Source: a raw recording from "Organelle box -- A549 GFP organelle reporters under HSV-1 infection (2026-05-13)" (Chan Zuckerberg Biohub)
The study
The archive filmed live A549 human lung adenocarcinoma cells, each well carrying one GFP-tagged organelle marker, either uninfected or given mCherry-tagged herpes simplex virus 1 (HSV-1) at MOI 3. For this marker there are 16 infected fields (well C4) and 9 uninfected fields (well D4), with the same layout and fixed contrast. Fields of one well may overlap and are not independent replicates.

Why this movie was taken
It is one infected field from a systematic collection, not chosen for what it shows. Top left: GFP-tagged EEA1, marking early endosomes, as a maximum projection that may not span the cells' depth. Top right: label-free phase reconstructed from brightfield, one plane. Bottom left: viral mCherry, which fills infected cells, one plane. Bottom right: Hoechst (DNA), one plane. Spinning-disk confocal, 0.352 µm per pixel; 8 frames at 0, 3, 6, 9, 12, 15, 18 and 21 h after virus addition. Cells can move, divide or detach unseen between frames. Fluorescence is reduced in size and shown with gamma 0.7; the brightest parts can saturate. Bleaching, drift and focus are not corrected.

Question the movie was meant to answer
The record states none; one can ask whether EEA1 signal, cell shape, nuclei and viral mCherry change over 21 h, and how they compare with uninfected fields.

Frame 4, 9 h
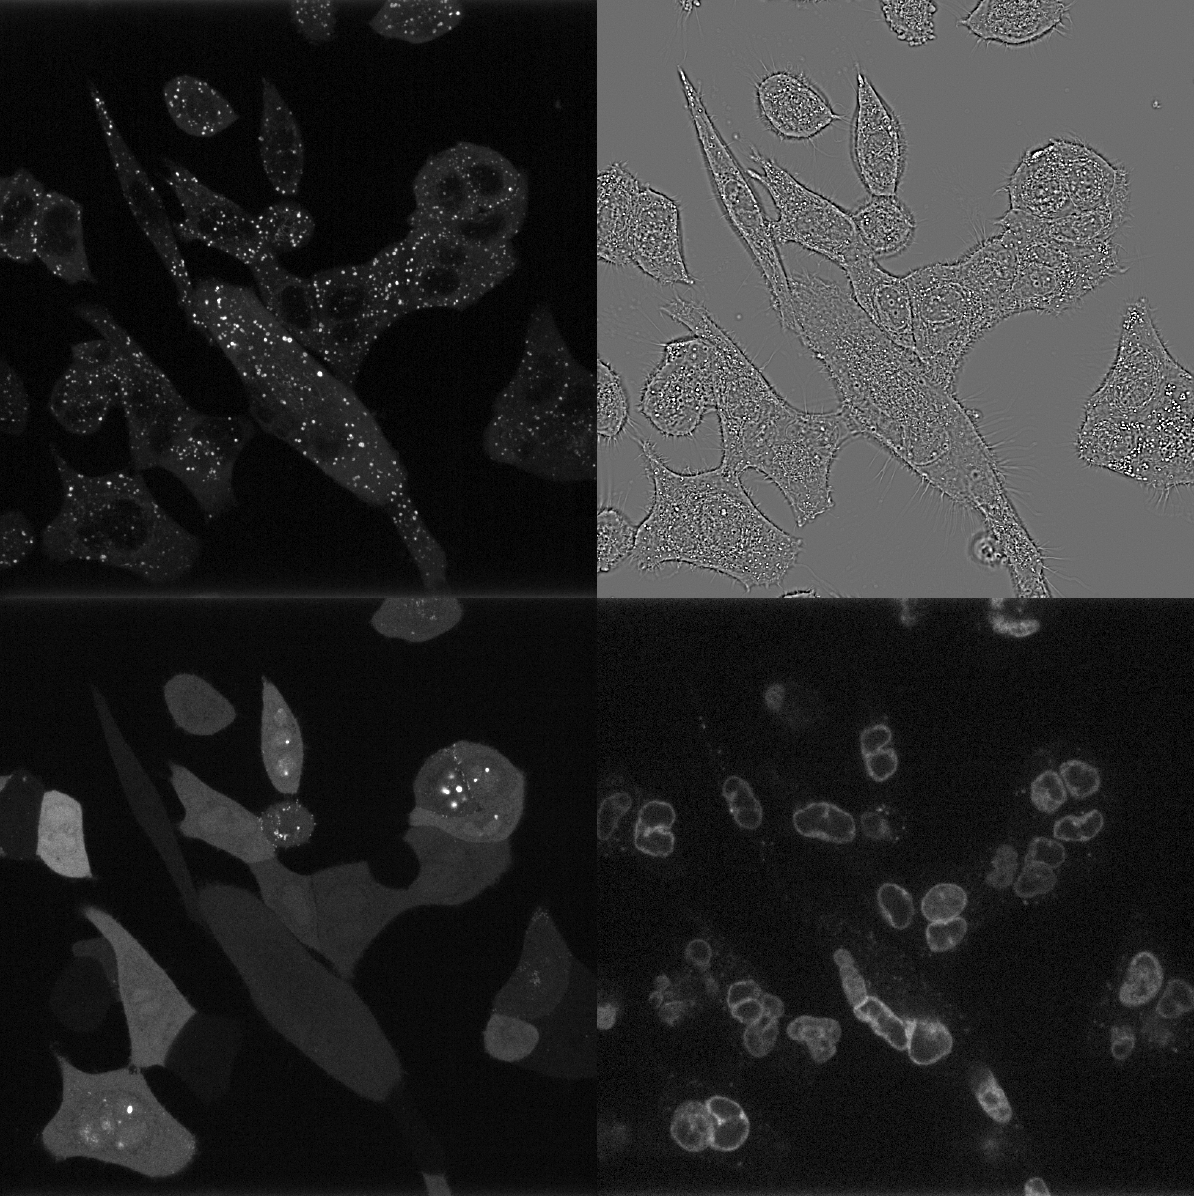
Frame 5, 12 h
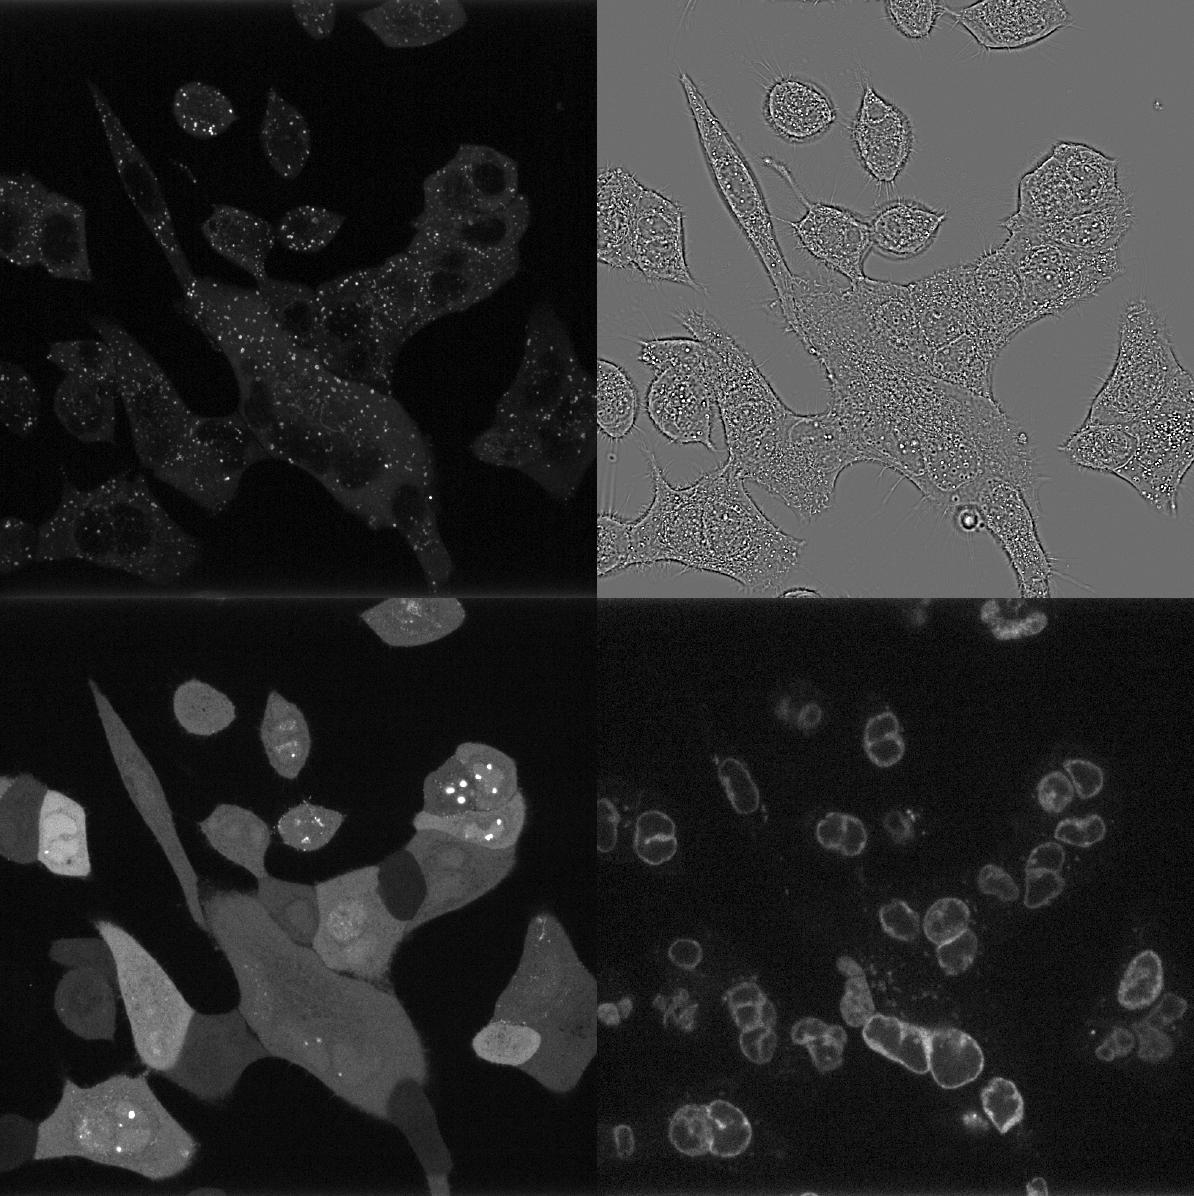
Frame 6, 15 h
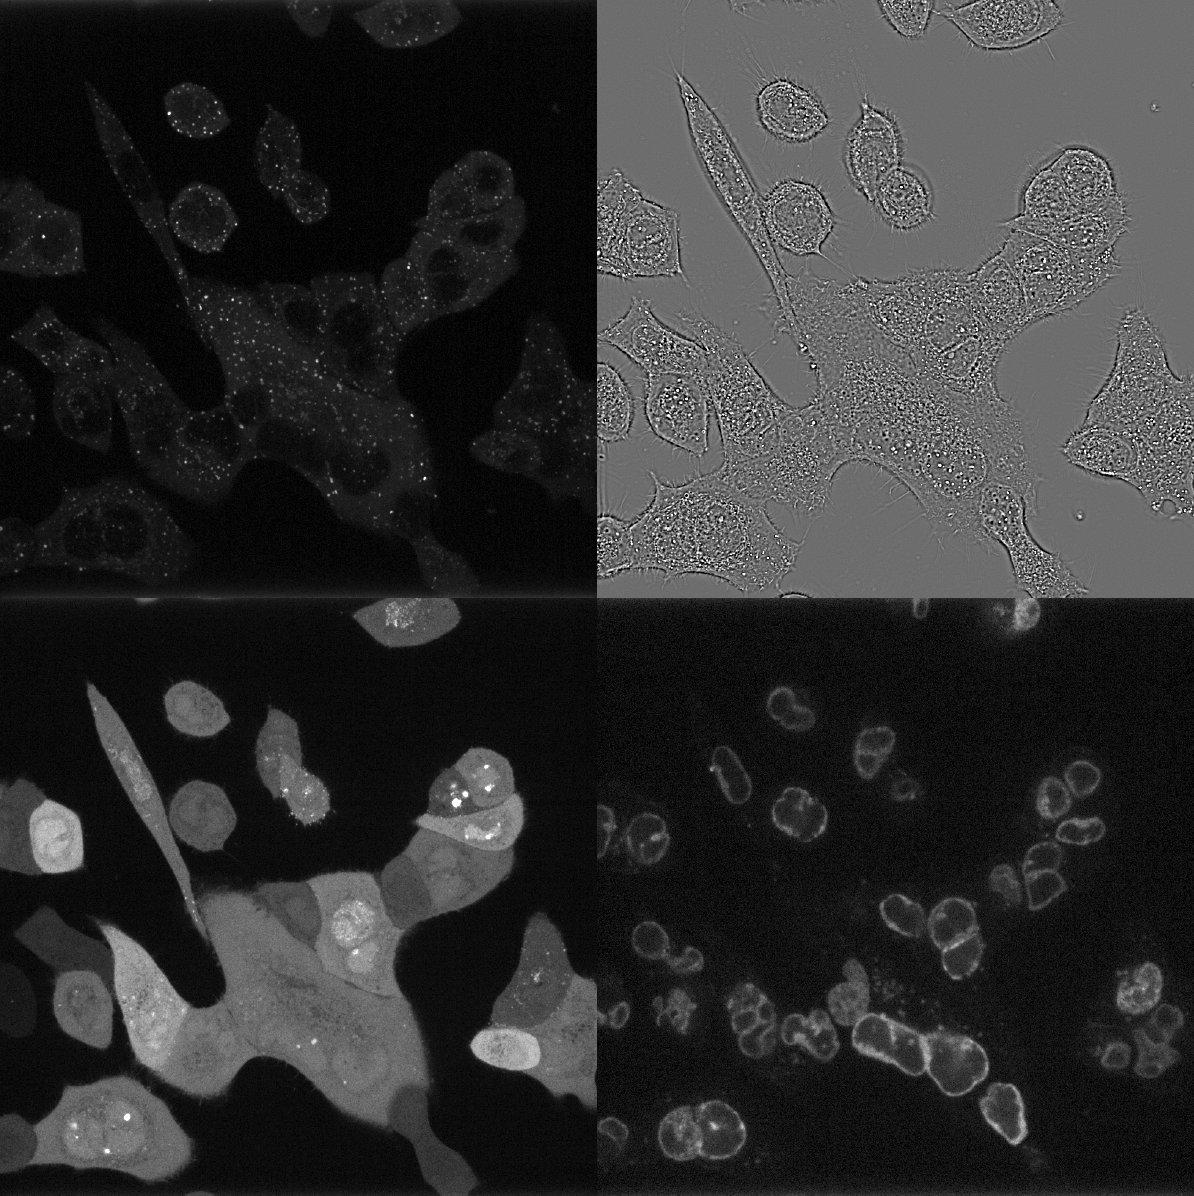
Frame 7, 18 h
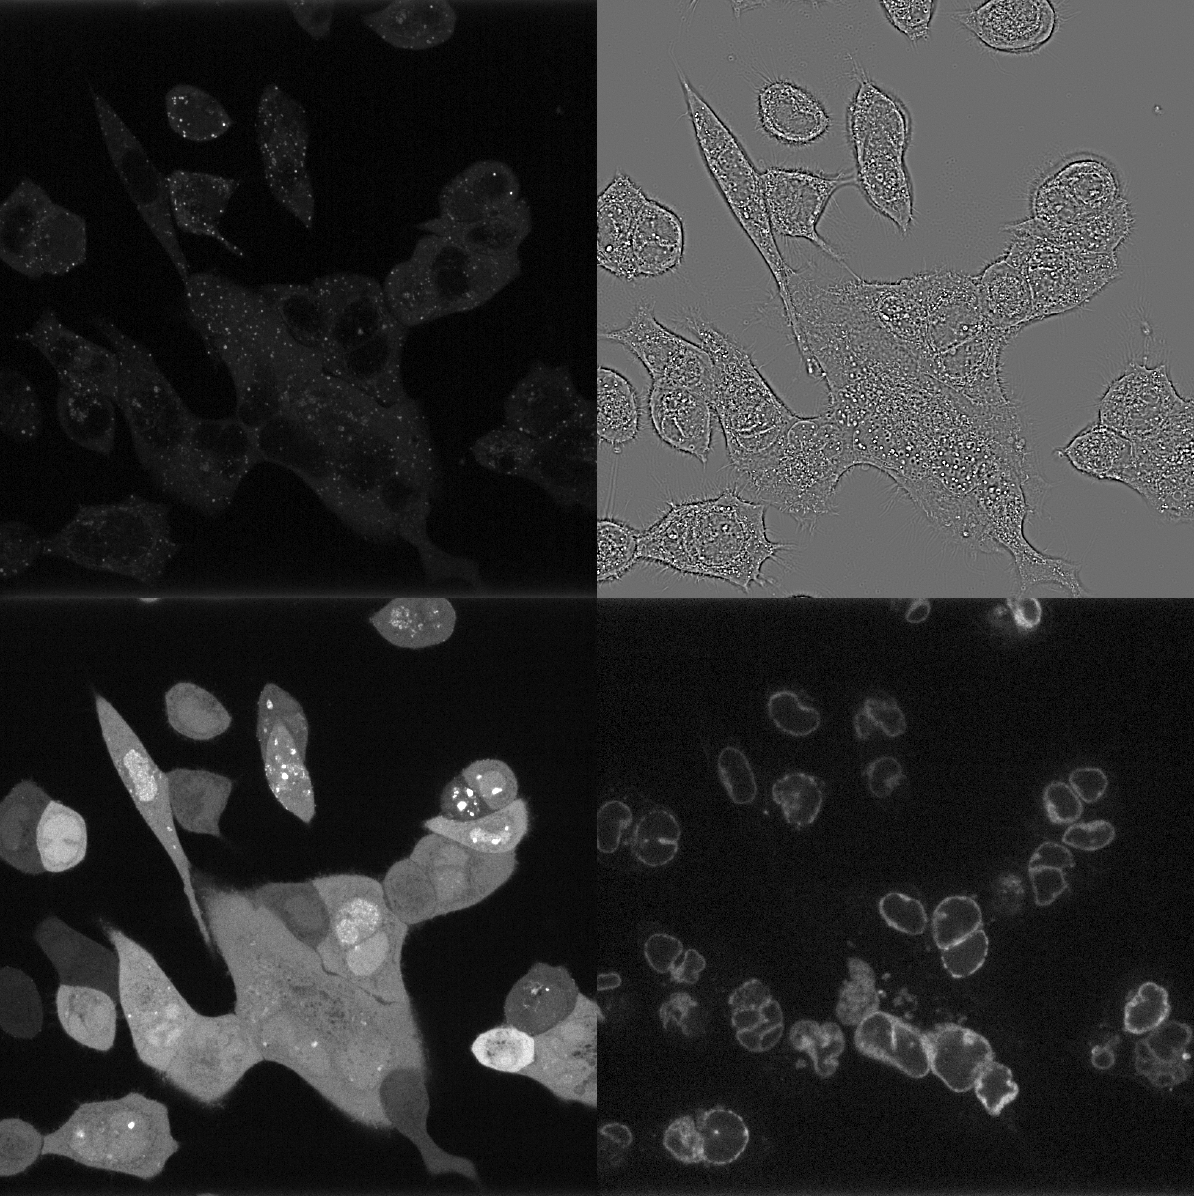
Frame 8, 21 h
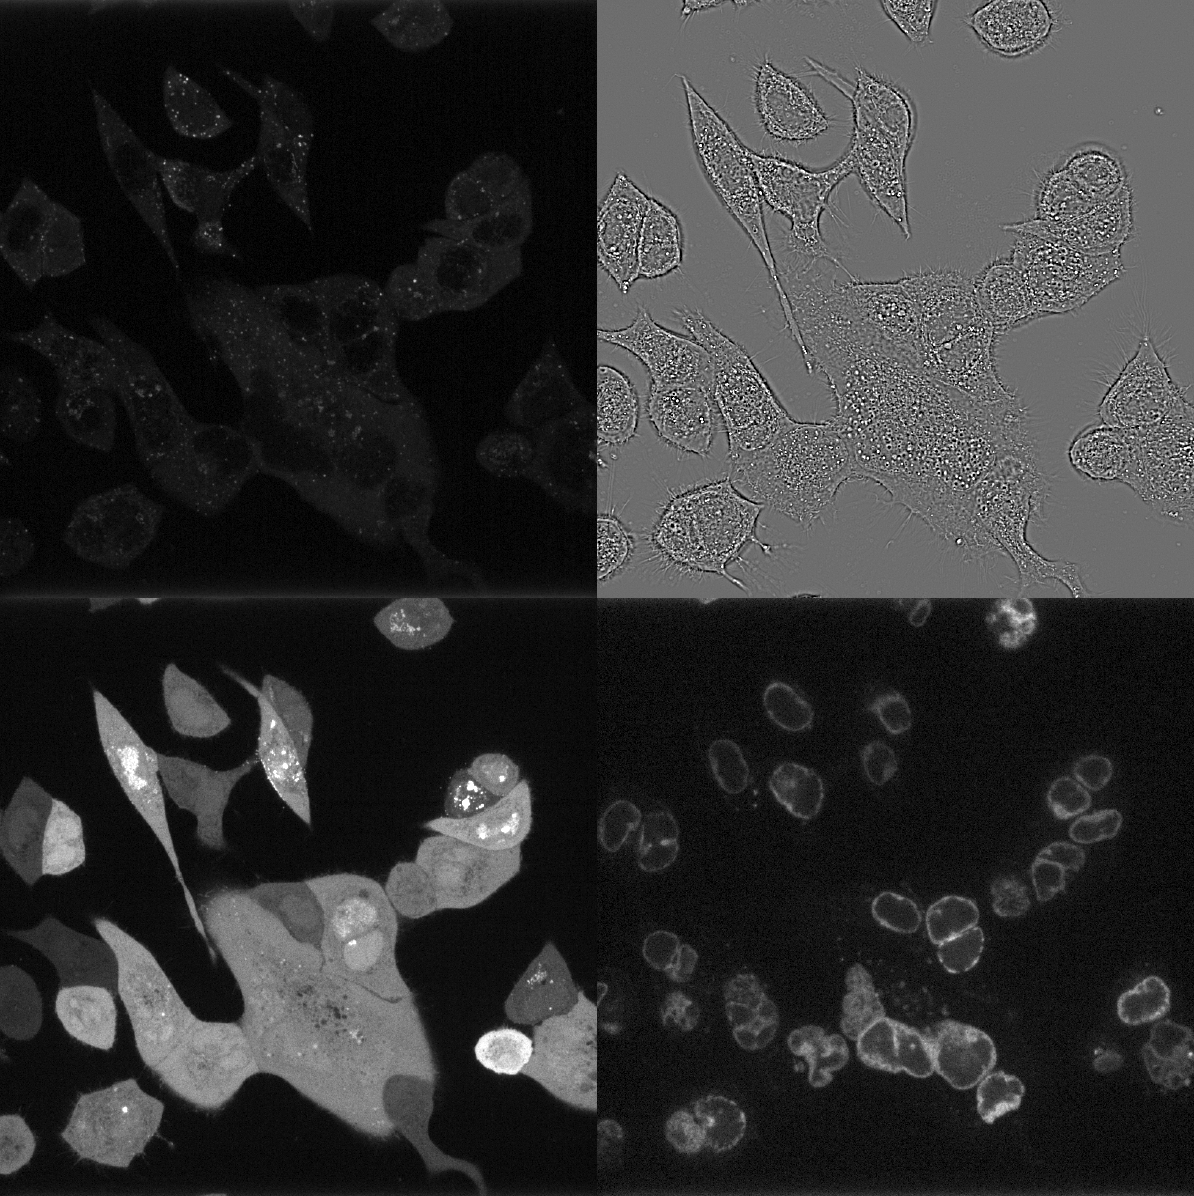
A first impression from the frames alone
One nucleus seems exempt from viral remodelling inside an apparently shared infected cytoplasm. Seen: mCherry surrounds the lobed nucleus without a visible border from 9 h, and its neighbours swell into hollow Hoechst rims, yet it stays lobed and textured to 21 h. A nucleus resembling it belonged to a separate mCherry-dark neighbour at 6 h. Inference: if the cytoplasm is shared, chromatin margination may need a replicating viral genome within that nucleus, and viral proteins arriving from the cytoplasm are not enough. A nucleus gained late by fusion, after incoming genomes were delivered, would be a natural test. Alternatives are a refractory or damaged nucleus, or an overlapping cell.

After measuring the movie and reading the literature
One nucleus keeps filled chromatin in infected giant cell
In one herpes-infected giant cell, one lobed nucleus kept a filled DNA pattern from 9 to 21 hours while the two nuclei touching it swelled and their DNA moved to the edge; whether it lacked viral DNA, was merely late, or came in by cell fusion was not tested.

Herpes simplex virus normally swells the nucleus and pushes host chromatin to its edge as viral replication compartments grow. Here one giant cell holds two such nuclei and a third, lobed one that stays filled.

What was not tested comes first. There is no membrane label, bleaching, viral-genome or replication-protein marker. Shared cytoplasm, fusion and absence of a viral genome are therefore inferences, and the count is one nucleus in one cell.

The appearance is real in 5 of 5 frames: rim/core Hoechst is 0.84-1.01, against 1.4-2.3 in the neighbours. The measure stays at 0.80-1.04 in an uninfected field and rises with infection. But the nucleus is not inert: it ends about 30% larger than at 6 h.

The raw excerpt could mislead. Hoechst and mCherry are single planes, GFP is a projection, and frames are 3 h apart. Cap-sectioning made a rimmed nucleus in field C4_5 look granular (2.35 to 1.19). The lobed nucleus has edges as sharp as in-focus uninfected nuclei at 9-15 h, so this is unlikely then and less excluded at 18-21 h.

Shared cytoplasm is plausible. At 9 h mCherry is even across the cell (51-60) and 21 in the neighbour. Later mCherry falls at the right edge of the lobed nucleus (409 to 344 at 21 h), which an overlying cell could also give; however, the hollow left nucleus has similar contrasts and signal is nearly level to the north-west. Fusion is one unseen event between 6 and 9 h, inferred from outlines. At 6 h the giant cell was itself scarcely above background, so calling the neighbour uninfected is weak.

Is the nucleus free of viral replication? A neighbouring folded nucleus shows mCherry filling gaps in its chromatin (r about -0.6); the lobed one shows none (-0.12 to 0.09). Against this, small mCherry foci sit over it at 12-15 h, denser than in clear cytoplasm. It may be late, as one C4_5 nucleus was before rimming between 12 and 15 h.

It is rare in what was seen: clearly mixed in 1 of 7 readable multinucleate cells, and persistent in 0 of 3 other infected fields. One apparently single-nucleus infected cell was also unrimmed, so a mixed cytoplasm is not required.

The rule invoked is already supported: without viral DNA synthesis, margination and swelling do not occur (PMC12262588). I found no printed mixed HSV-1 giant cell in open titles and abstracts. Verdict: a real single appearance, compatible with a known rule, not a test of it.

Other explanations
Percentages are judgements and sum with the 50% above.
1. Delay with a genome present: counted within the 50% (about 25%). For: in C4_5 a nucleus in a two-nucleus cell went from rim/core 1.08 at 12 h to 2.00 at 15 h; the mCherry foci could be early viral structures. Against: no rim in 12 h.
2. Separate cell over or under the giant cell (20%). For: single-plane mCherry, projected GFP, mCherry step at the right edge of the nucleus. Against: the hollow left nucleus has similar steps; mCherry continuous to the north-west; no border seen by eye in GFP or phase except that with the left neighbour.
3. Section plane (15%). For: a nucleus in C4_5 went from 2.35 at 18 h to 1.19 at 21 h when cap-sectioned; the edges soften at 18-21 h. Against: edge gradient at 9-15 h.
4. Damaged or refractory nucleus (15%). For: it was lobed by 3-6 h, before the supposed fusion. No direct test.

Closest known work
Nearest opened: PMC12262588 (passages). Same: chromatin margination and nuclear volume increase require HSV-1 DNA replication; absent with ICP8-null virus or PAA. Differs: fibroblast populations under a block, not nuclei in one cytoplasm. What is left as new: one apparent mixed-state giant cell, without a genome marker.
PMC6832731 (passages): time course of margination and nuclear growth; no mixed syncytium in the passages read.
PMC5962101 (passages): syncytia scored by counting nuclei, not by nuclear state.
PMC13556964 (passages): infected-uninfected fusion; nuclear state not discussed in the passages read.
PMC5378911, PMC5473834, PMC8673650: openings only, margination in general.
Searches for mixed nuclei and heterokaryons gave no direct match among open titles and abstracts; older or closed work may hold one.

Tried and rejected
- Withdrawn: the bright cell at (509, 459) as an unrimmed single-nucleus case. It is rimmed at 12-18 h and looks filled only at 21 h.
- Withdrawn: 'no mCherry step around the lobed nucleus'. There is one at its right edge.
- Not used as a rate of unremodelled nuclei: 19-43% of segmented nuclei below rim/core 1.05 at 21 h. It includes cap sections, touching nuclei and folded infected nuclei.
- Lower-left two-nucleus cell as a repeat: 1.18 vs 1.52 at 15 h, but mCherry equally enriched in both (1.42, 1.43); a difference of degree.
- Left neighbour as a second fusion: mCherry 104 to 311 from 12 to 15 h reaches the giant cell's level, but a border line remains at 15 h by eye.

